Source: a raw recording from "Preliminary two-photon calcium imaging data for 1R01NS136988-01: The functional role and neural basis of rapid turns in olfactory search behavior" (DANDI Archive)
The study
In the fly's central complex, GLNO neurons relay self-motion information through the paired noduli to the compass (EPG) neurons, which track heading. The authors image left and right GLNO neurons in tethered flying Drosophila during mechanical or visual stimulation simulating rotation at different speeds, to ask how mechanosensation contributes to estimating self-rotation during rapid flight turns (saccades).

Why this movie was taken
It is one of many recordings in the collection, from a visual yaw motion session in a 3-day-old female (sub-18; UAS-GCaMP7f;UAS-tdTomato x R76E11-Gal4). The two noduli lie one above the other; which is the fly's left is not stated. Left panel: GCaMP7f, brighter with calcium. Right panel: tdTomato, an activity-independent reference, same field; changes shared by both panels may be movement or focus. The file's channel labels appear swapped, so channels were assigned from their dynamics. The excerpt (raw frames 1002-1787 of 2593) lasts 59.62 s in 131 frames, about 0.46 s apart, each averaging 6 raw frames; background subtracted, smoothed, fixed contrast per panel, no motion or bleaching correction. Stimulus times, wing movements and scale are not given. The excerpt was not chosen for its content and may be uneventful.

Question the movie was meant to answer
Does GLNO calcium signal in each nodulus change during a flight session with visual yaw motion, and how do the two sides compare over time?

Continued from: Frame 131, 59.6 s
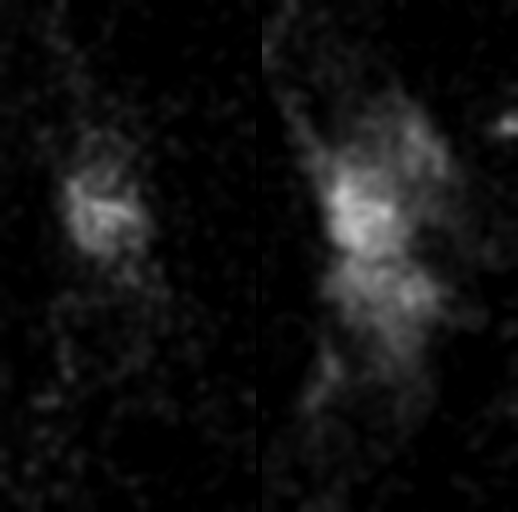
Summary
GLNO neurons bring self-motion signals to terminals in the paired noduli, probably two cells per side. Other work indicates that they inhibit PEN neurons there (PMC6150698), which help move the EPG heading bump, so the left-right difference probably carries turn direction.

The pair began weakly active and near balance (0.0 s). By 1.4 s calcium surged through the upper terminals while the lower fell. Activity then switched repeatedly. The upper side dominated at about 1.4-3.2, 7.8-11.9, 14.2-16.1, 21.1-25.2, 26.1-28.4, 32.1-37.1, 38.5-41.3 and 44.9-53.7 s, and from 57.3 s to the end. The lower side led at about 4.1-5.5, 16.5-18.3, 28.9-31.2, 41.7-44.0 and 54.1-56.4 s. Both were dim near 6.0, 7.3 and 18.8 s, and at 12.4-13.3 s the lower kept only a slight lead.

Long plateaus probably required continued firing. Separate excitation of each side, with crossed inhibition or withdrawn tonic drive on the other, would explain the alternation and the shared lulls.

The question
Partly. GLNO calcium clearly changes in both noduli, and strong activity is one-sided: upper terminals bright and lower ones nearly dark at 14.7 and 44.9 s, lower terminals dominant from 16.5 to 17.9 s, near balance at 0.9 and 25.7 s. The sides are mostly opposed (correlation about -0.66) but not strict mirror images, because they can be dim together. The upper side leads for about 38 s and the lower for about 13 s. tdTomato rises with calcium in whichever nodulus is active but not in the curved process nearby, which suggests GCaMP7f bleed-through more than whole-tissue movement. Its swings are proportionally far smaller than those of GCaMP7f, and lower tdTomato often stays clear while lower calcium is nearly absent. Without stimulus or wing records, the movie cannot show that visual yaw caused these changes, or which turn direction each side prefers. Similar alternation appears in three other flies with visual motion and in one with mechanosensory stimulation, so the pattern alone does not identify its cause.

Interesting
1. The quieter terminals fall below their balanced calcium level and often stay dark as the active side weakens (28.4, 37.1, 46.3, 59.6 s). This could be crossed inhibition or lost tonic drive that follows input direction. Moderately sure of the pattern, unsure of the mechanism. Test: silence one side, or record GLNO voltage, during known yaw.

2. Upper phases take up about three times as much time as lower ones. This could reflect biased stimulation or steering, or unequal GLNO excitability. Upper surges are also about 30% brighter, but little of that gap remains after allowing for the brighter tdTomato above, so it is probably mostly labelling or focus. Sure of the timing here, unsure it is general. Test: balanced yaw in both directions across flies, with motion-corrected ratios and wing tracking.

3. Upper calcium can dip and recover with no lower surge between (9.6, 34.4-34.9, 46.3, 50.4 s). Terminals may follow fluctuating yaw speed rather than adapt at a fixed rate. Fairly sure of the time courses, tentative on meaning; the 9.6 and 46.3 s dips came with some tdTomato dimming. Test: speed steps and ramps with faster imaging.

